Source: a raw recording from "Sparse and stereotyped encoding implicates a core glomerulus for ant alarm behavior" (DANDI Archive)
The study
The authors image odour-evoked calcium signals in the antennal lobe, the brain's first smell centre, of living clonal raider ants (Ooceraea biroi). They ask how alarm pheromones are represented across its glomeruli, and how alike this is between individuals.

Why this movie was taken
It is one of many recordings with alarm pheromones, general odorants or paraffin oil (negative control), from the unilateral alarm pheromone set; it was not chosen for what it shows. A worker 92-99 days into adulthood received 12% 4-methyl-3-hexanol, an alarm pheromone, from 2.3 to 7.3 s. Olfactory sensory neurons express GCaMP6s (brighter when calcium rises); their axons end in the glomeruli. Right antennal lobe; up is lateral, right anterior, but the picture may be rotated or mirrored. Left: fluorescence, dim planes brightened. Right: rise over the first two volumes, black 0% or less to white +150%; falls are not shown, and movement or depth drift can cause speckle, patches or bright edges. Two-photon maximum projection of 8 of 33 planes (35-140 µm deep), so depth is lost; sideways movement corrected, bleaching not. 40 volumes, about 1.2 s apart, 0-47.18 s; 0.385 µm per pixel.

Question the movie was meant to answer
Does calcium change in the antennal lobe around the odour stimulus, and if so where, when and for how long?

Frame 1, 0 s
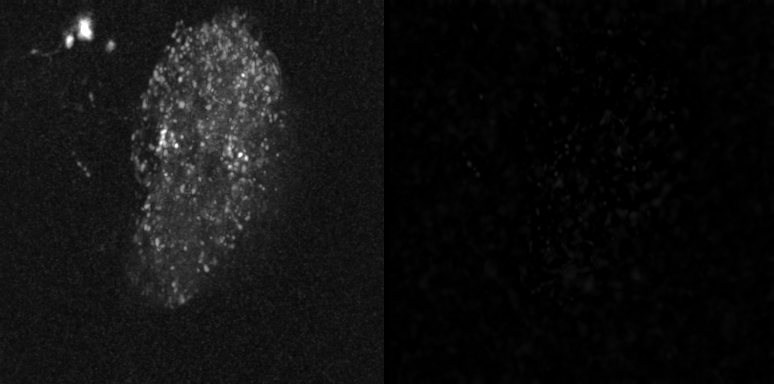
The antennal lobe is at rest, with its sensory axons waiting for odour. Olfactory sensory neurons in the antenna send axons into this lobe, where those using the same receptor generally converge on one glomerulus and pass their signal to projection neurons and local interneurons. Clonal raider ants have roughly 500 glomeruli. When an odorant opens receptor channels, the neurons fire, calcium enters their terminals and GCaMP6s brightens, so this signal reports sensory input rather than the lobe's output. The experiment asks which glomeruli 4-methyl-3-hexanol recruits: a few dedicated ones or a broad set.

The lobe appears as an elongated neuropil densely filled with labelled axons. Its many bright puncta are probably axonal swellings, or spots of concentrated indicator, and should not be read as active glomeruli, since resting brightness also depends on expression and on how much axon is present. The few intense bodies outside the lobe, one trailing a thin process, may be other labelled cells; their identity is uncertain.

Odour arrives only at 2.3 s. The calcium-rise map shows just faint scattered specks, but this volume helps define the baseline, so it would look nearly empty even if the neurons were firing spontaneously at a steady rate.

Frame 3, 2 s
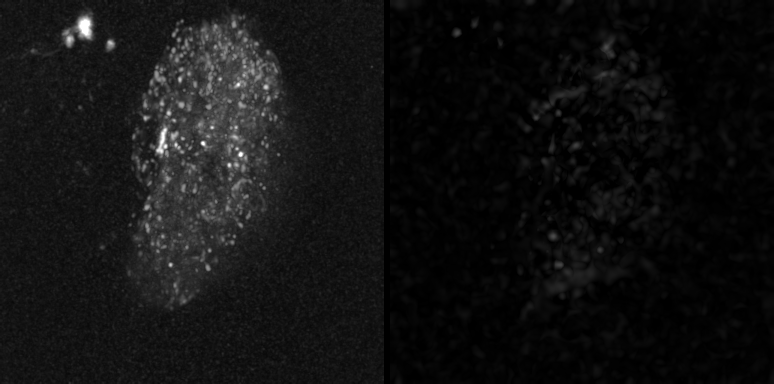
The sensory axons show no clear odour response yet. This volume falls right at valve opening (2.3 s), and odour still has to reach the antenna, cross the sensillum fluid to the receptors and trigger spikes that travel to the lobe, so little or no evoked calcium would be expected so soon.

The GCaMP6s map does become patchier, with weak rises scattered across the lobe and a faint broader haze toward one end. No compact, glomerulus-sized unit stands out. Individual puncta appear, fade or change shape, the elongated bright axonal structure near the lobe's edge looks more continuous, and specks also arise beside the labelled bodies outside the lobe. Such mixed changes fit a small depth shift of the brain better than firing. This is also the first volume not included in the baseline, so ordinary fluctuations show more strongly. A weak, early broad input cannot be excluded; it should grow and hold its place in the next volumes if real.

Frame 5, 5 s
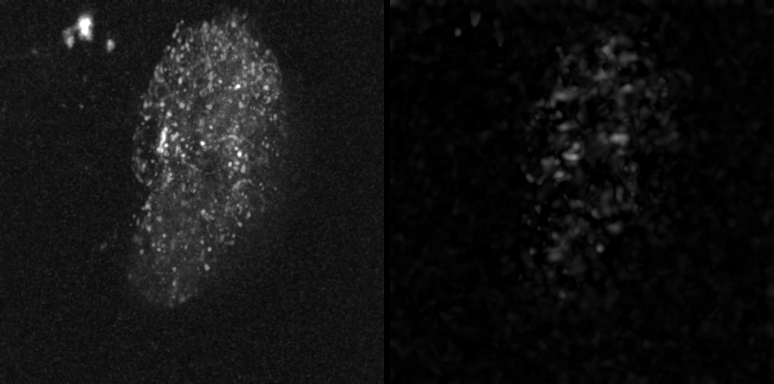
The sensory axons may be starting to respond at a few points, but movement of the brain can explain most of this change. The odour has been on for about 2.5 s, long enough for receptor neurons to fire and load their terminals with calcium. Two compact sites stand out from the GCaMP6s speckle. A small spot in the middle of the broad half is suddenly much stronger than at 4 s, and the raw fluorescence there rises too. A band on the margin facing the labelled bodies outside the lobe was already faintly present at valve opening, so odour did not start it, but it has about doubled since, which input from the odour could explain.

Against a broad response, the other rises are fragmented and scattered along almost the whole lobe, and the lobe itself does not brighten overall. Puncta are changing too, and the thin process beside the outside bodies fades, as expected if the tissue is shifting in depth.

The early haze toward one end has not held its place, which weakens the idea of a broad early input. Calcium evoked in a few glomeruli should persist in the same patches, then decline after 7.3 s.

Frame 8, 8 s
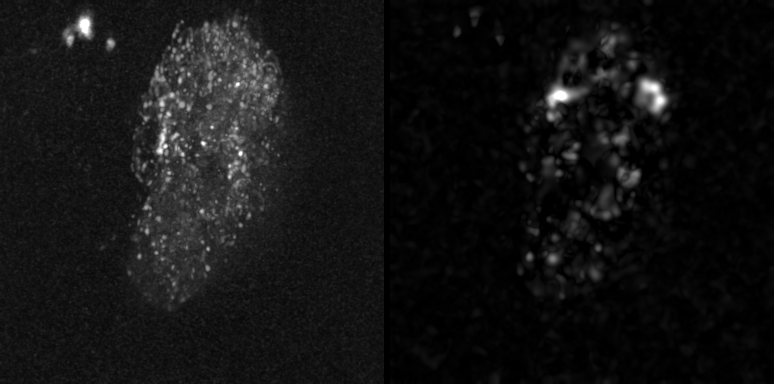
A small set of sensory inputs now loads with calcium, the first convincing candidate for an odour response. Axon terminals in two compact, glomerulus-sized areas on opposite margins of the lobe's broad half drive it. The one facing the outside bodies, a faint band at 5 s, doubled at 6 s while the odour was on; the other appears faintly only around 7 s, then both jump by 8 s. Both also brighten in the raw fluorescence, the first by about half, and the second looks hazier between its puncta, as expected if terminals throughout a glomerulus brighten. In two other trials of this ant with the same odour, both sites rise at these same times, which makes chance movement an unlikely cause.

The peak so far falls just after valve closure at 7.3 s. Slow odour delivery, odour lingering around the receptors or GCaMP6s lag could explain this. Because the first site rose before closure and the second had begun by then, an odour-off response is unlikely to explain either onset.

The small central spot seen at 5 s persists, and a ring-shaped unit, faint at 7 s, strengthens beyond it. Still, the elongated axonal structure breaks up and specks rise beside the outside bodies, so the weaker scattered rises probably include depth shift.

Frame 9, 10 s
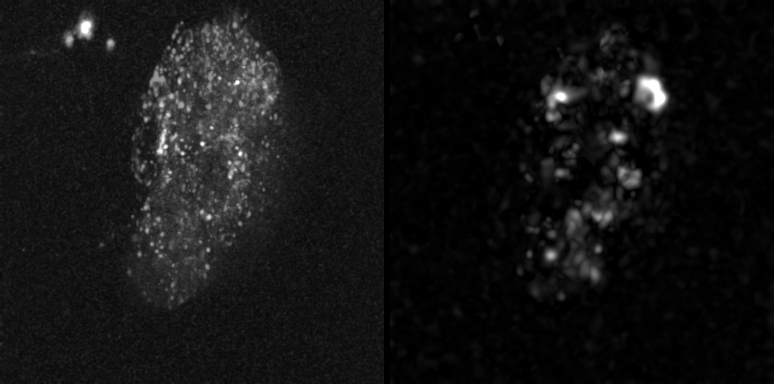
The two candidate glomerular inputs now part ways, which suggests that their receptor neurons follow different time courses. About 2.4 s after valve closure, calcium is still climbing in the terminals of the later-starting unit, whose rise has filled out into a thick C around a weaker core. The earlier-starting unit on the opposite margin has shrunk to a smaller peak. In honeybees, sensory axons branch mainly in the outer regions of a glomerulus [PMC4148592]; a similar layout here could explain the C and the fainter ring, which holds its place.

The specks beside the outside bodies fade while the C grows, so depth drift is a poor explanation for it, though drift could contribute to the other unit's decline. Lingering odour, slow GCaMP6s decay or continued firing could each prolong the signal.

The small spot between the C and the ring, already raised since 5 s, more than doubles in place, so it is a second early-starting candidate. In the lobe's narrow half, diffuse patches strengthen, and one rounded patch doubles while its raw fluorescence rises to a third above baseline. These may be weaker, later inputs, but need to persist to count.

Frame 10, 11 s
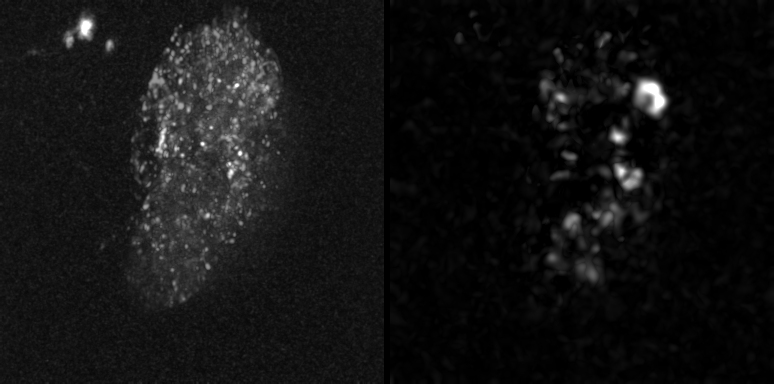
The lobe's sensory input is narrowing to a few persistent sites, nearly 4 s after valve closure. Terminals in the C-shaped unit keep their calcium near its peak: the core partly fills in, so its centre probably holds responsive terminals too, but the rim is no longer rising and fewer of its terminals are at the map's ceiling than at 10 s.

The ring-shaped unit strengthens in place into a brighter, lobed cluster, and puncta there brighten in the raw fluorescence. Its receptor neurons may respond later or more slowly, although a depth shift bringing those puncta into view could add to it. The small spot between the two also holds its place and strength, making it a better candidate for a weak input, perhaps part of a glomerulus.

The earlier-starting unit fades further, to well under half of its 8 s rise. As neighbouring inputs rise while it falls, bleaching or slow GCaMP6s decay alone cannot explain the split; different receptor kinetics or local drift could. In the narrow half, most diffuse patches weaken and rearrange, but the rounded one keeps its place and strength, so it is the best candidate input there.

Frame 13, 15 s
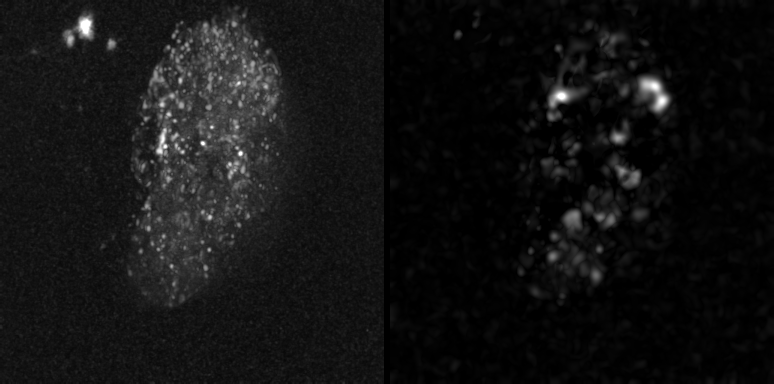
The strongest sensory input is recovering. Calcium in the C-shaped unit's terminals has fallen steadily since its peak near 10 s, and by 15 s, about 7 s after valve closure, the raw fluorescence has lost about half of its rise. The weaker core and inner side dim most, leaving two hot spots on the outer rim. The lobed ring and the small spot beside it also fade in place. This shared decline without displacement fits receptor neurons falling back toward rest as calcium is cleared and GCaMP6s releases it, though bleaching may add a little.

On the opposite margin, the earlier-starting unit rises again: a small focus with thin arms, at the same place and with the same outline as at 6-8 s, strengthens over successive volumes and is sharply brighter by 15 s, in the raw fluorescence too. Because it is the same structure, its axons may still hold raised calcium, with the dip and return coming from changes in firing or from the tissue moving slightly in depth.

In the narrow half, the rounded patch holds its place and strength, which fits a weak, slow input. Its neighbours still fluctuate.

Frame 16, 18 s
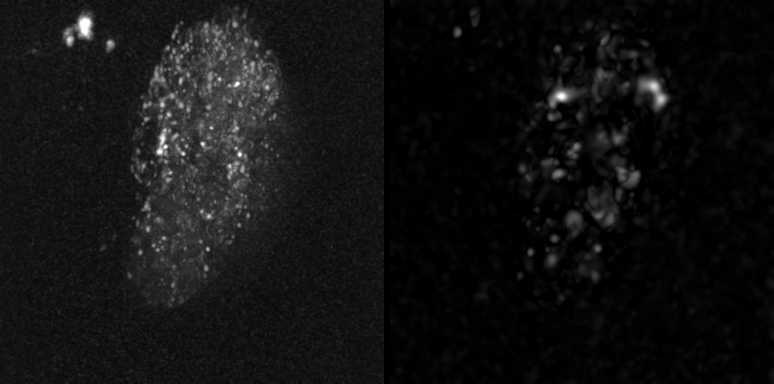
The strongest sensory input keeps recovering, slowly, about 11 s after valve closure. Terminals in the C-shaped unit lose calcium signal with each volume: its rise has fallen to about half of its peak, and the rim's two hot spots survive but are clearly dimmer by 18 s. The small spot fades too, while the lobed ring loses only a little. Such a slow tail probably combines tapering receptor-neuron firing, perhaps sustained by lingering odour, with calcium clearance and GCaMP6s decay.

On the opposite margin, the focus dips at 16 s, peaks at 17 s and dips again, keeping its branched outline. The narrow half's rounded patch varies in step with it, while the haze beside the small spot does the reverse. Alternation this fast, with opposite signs, fits tissue shifting in depth between volumes better than repeated firing and clearance. Beneath that wobble, the rounded patch has also stepped down from its level at 10-15 s, much as the C has, so a weak odour input remains the better reading of its longer course.

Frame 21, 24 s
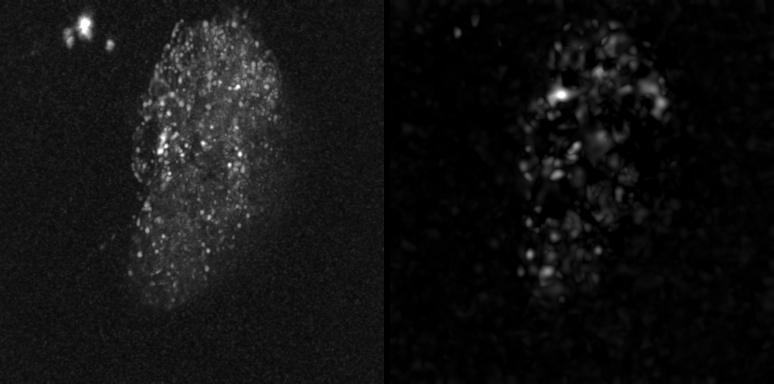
The sensory terminals keep returning toward rest, now about 17 s after valve closure. Recovery in the C-shaped unit pauses until 21 s, then resumes: both rim spots dim through 22-24 s to their weakest level since the peak. The lobed ring falls more steadily to a faint, grainy remnant, and the small spot, after a brief rise at 19-21 s, shrinks to a pale cup. Together they suggest fading odour-linked input, with receptor firing probably approaching its resting rate, although drift and bleaching may contribute.

The opposite-margin focus still flickers, dim at 21 s, bright at 22 s, dim at 23 s and strongest at 24 s. Scattered patches across the lobe also strengthen at 24 s, including a new bright spot in the narrow half near the same margin, as the raw pattern of puncta shifts away from its earlier look; tissue moving in depth is more likely than a second odour response. The narrow half's rounded patch swings with the focus until 23 s but has declined overall to less than half of its 15 s level. A weak input recovering like the C, with movement on top, would look like this.

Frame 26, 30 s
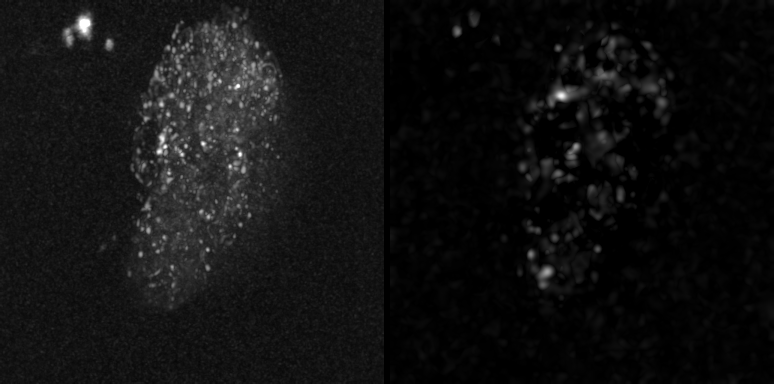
The odour-linked input at the C-shaped unit is now close to gone, about 23 s after valve closure. Its terminals hold a weak residual signal until about 27 s, then both rim spots dim through 28-30 s until they barely exceed the patches around them. The small spot's pale cup breaks up, and the lobed ring all but disappears. With calcium clearance continuing and no second rise at these sites, their receptor neurons are probably back near resting firing, although uncorrected bleaching would also lower the signal.

On the opposite margin, the branched focus stays bright until 29 s and weakens only at 30 s, long outlasting the C. A lasting depth offset could hold it up. However, this site also stays raised for tens of seconds in two other trials of the same ant, so prolonged firing or slow calcium clearance in its axons is at least as plausible. The central haze strengthens at 27-28 s, then fades, while specks at the outside bodies persist, consistent with some tissue movement.

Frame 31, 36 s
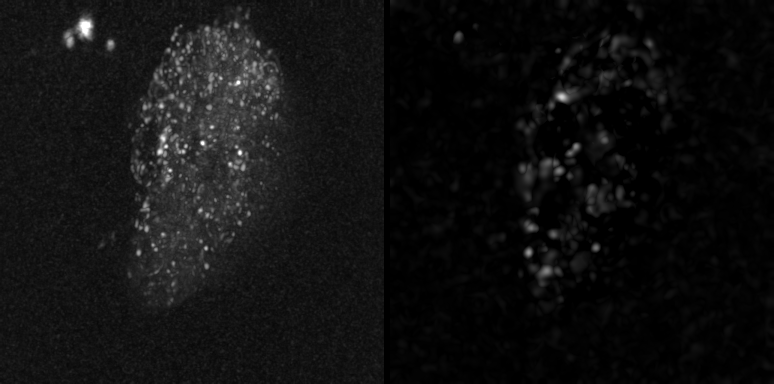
The sensory input at the C-shaped unit has ended as far as this recording can tell, 29 s after valve closure. No site that responded earlier builds a new, sustained rise, and the C no longer stands out from its surroundings. Its receptor neurons are therefore probably near resting activity, though bleaching could hide a small remnant.

The branched focus may be recovering too. It dims at 31 s and rebounds at 33 s, but each high point is lower than the last, from 29 to 33 to 35 s, and its raw fluorescence declines as well. A slowly falling calcium signal with fast movement on top would look like this; drift alone remains possible.

Other changes look more like tissue movement than signalling. The central haze nearly vanishes at 34 s, returns strongly at 35 s and weakens again, while the specks beside the outside bodies also change between volumes. Small patches along the focus's margin, toward the narrow half, strengthen by 34-35 s; the brightest of them has been up since the tissue seemed to shift around 24 s. Local spontaneous firing is possible, but the punctate pattern fits depth drift better.

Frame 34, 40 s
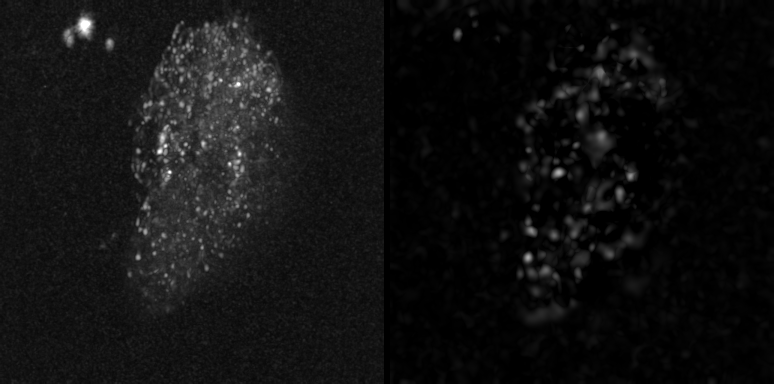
The alarm-pheromone input stays off, about 33 s after valve closure. The C-shaped unit's terminals do not refill with calcium, and no compact glomerulus-sized area builds steadily, so the receptor neurons that responded there are probably still near resting firing.

The remaining fast changes fit brain movement better than signalling. The branched focus dims at 38 s, rebounds at 39 s and is weak again by 40 s, too erratic for one calcium transient clearing. Rises across much of the lobe dip with it at 38 s, but the central haze is strong again at 39-40 s. A lobed patch deeper in the broad half breaks into curved streaks, and a bright central punctum in the raw fluorescence fades, as if structures were leaving the sampled planes.

The small patches along the focus's margin dip at 38 s with the rest of the lobe and mostly return at 39-40 s. Sharing that dip points to movement rather than spontaneous firing there. Faint bands at the narrow tip and along its edge appear only at 40 s, so they are probably edge effects of the same shift.

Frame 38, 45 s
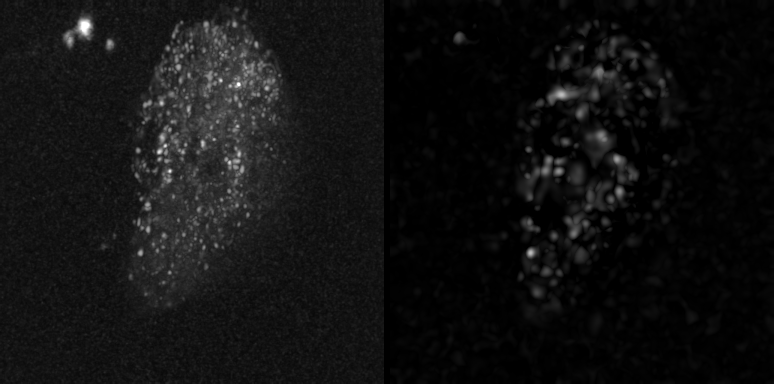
The sensory input stays near rest, about 38 s after valve closure, and what changes now is most likely the brain's position. Several unrelated sites switch together between 41 and 42 s, then largely hold to 45 s: an elongated patch near one margin of the broad half, probably the branched focus again, a cluster of small blocks further along that margin, and a smooth oval beside it. Meanwhile the bands at the narrow tip and along its edge fade, and the rise at the outside bodies spreads and dims. In the raw fluorescence, the bright axonal structure weakens while puncta on the opposite side stand out. Receptor neurons could fire together, but a single step in depth explains these opposite changes better, including those outside the lobe.

The oval is glomerulus-sized and strengthens slightly to 44 s, so weak spontaneous input there remains possible. The central haze barely changes across the step, so depth drift accounts for it less well than earlier notes implied; slow calcium change is an alternative.

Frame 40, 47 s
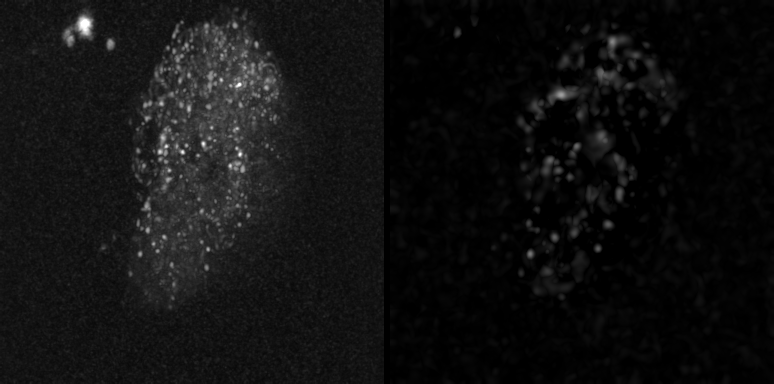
The recording ends with the sensory input still near rest at the C-shaped unit, about 40 s after valve closure, and with the brain probably shifting again. The oval and the small blocks beside it hold through 46 s; by 47 s the oval is gone and the blocks have shrunk, and the lobe's pattern of rises again resembles 39 s, before the depth step. The band at the narrow tip seen at 40 s does not come back, so this looks like a partial return toward that earlier position. The oval's loss together with its neighbours makes spontaneous input there less likely. The branched focus peaks at 46 s and dims, still flickering, whereas the central haze fades less and remains unexplained.

Across the movie, the best evidence for odour-evoked calcium is in a few compact sites: a unit on the margin facing the outside bodies that rose first, during the odour, and the C-shaped unit, which peaked near 10 s and faded until about 30 s. This suggests sparse, prolonged input. Both sites rise at the same times in two other trials of this ant, but without a paraffin-oil control this cannot prove that the pheromone itself was the cause.

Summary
Olfactory sensory neurons carry odour signals from the antenna into glomeruli of the antennal lobe, where calcium in their terminals brightens GCaMP6s. The terminals were near rest at 0-2 s, and most changes up to 5 s were too scattered to separate from brain movement. At 6 s, while the odour was on, a compact site on the margin facing the labelled bodies outside the lobe doubled its rise; by 8 s, just after valve closure at 7.3 s, it and a second site on the opposite margin had risen strongly. The second filled into a C-shaped unit, peaked near 10 s, fell to about half by 17-18 s and faded into its surroundings by about 30 s. A ring-shaped unit, a small central spot and a rounded patch in the narrow half rose more weakly and also declined. The first site dipped at 11-12 s, returned in the same place by 15 s as a flickering branched focus, weakened after 29 s and was still raised at 47 s. Most other later changes fit depth shifts, around 24 s and at 41-42 s. Slow clearance of calcium and tapering firing probably shaped the C's decline.

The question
The movie answers it partly. Calcium very probably changed around the stimulus in a few places rather than across the whole lobe. The C-shaped unit is the best evidence: absent at 0 s, faint at 7 s, strongest near 10 s, weaker at 18 s and indistinct at 36 s, so its signal lasted roughly 20 s. The first site rose earlier, during the odour, and outlasted it. In two other trials of this ant with the same odour, at 12% and 48%, both sites rose at the same places and times, and the ring-shaped unit rose too; three other ants show a strong site on the C's margin and a second site in a similar place to the ring. That makes chance movement an unlikely cause. Depth drift, bleaching and hidden falls still limit the count of responding glomeruli and exact durations, and without a paraffin-oil control air flow or odour-timed movement cannot be ruled out.

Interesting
1. Terminals in the C-shaped unit kept their calcium raised long after valve closure. Lingering odour, continued firing or slow calcium clearance could explain this; a prolonged alarm input is a guess. I am fairly sure of the persistence, not its cause. Measuring odour at the antenna, varying pulse length and recording receptor-neuron spikes would test it.

2. The opposite-margin site rose about two volumes before the C, dipped soon after the C appeared, then returned and outlasted it. The early start and long persistence recur in two other trials of this ant, so I am fairly sure of them; I found no clear counterpart in three other ants. The dip could mean different receptor kinetics or presynaptic inhibition, but depth wobble is at least as likely, and my confidence in its cause is low. A calcium-insensitive red marker, a paraffin-oil trial and GABA-receptor blockers would separate these.

3. The C's rim rose before and outlasted its core, and the rim outlasts the core in a second 12% trial of the same ant. Sensory terminals may be denser at the rim, as in honeybees [PMC4148592], or two neighbouring glomeruli may be superimposed. The pattern is fairly clear; its meaning is uncertain. Single-plane imaging followed by synaptic staining of the same lobe would tell.

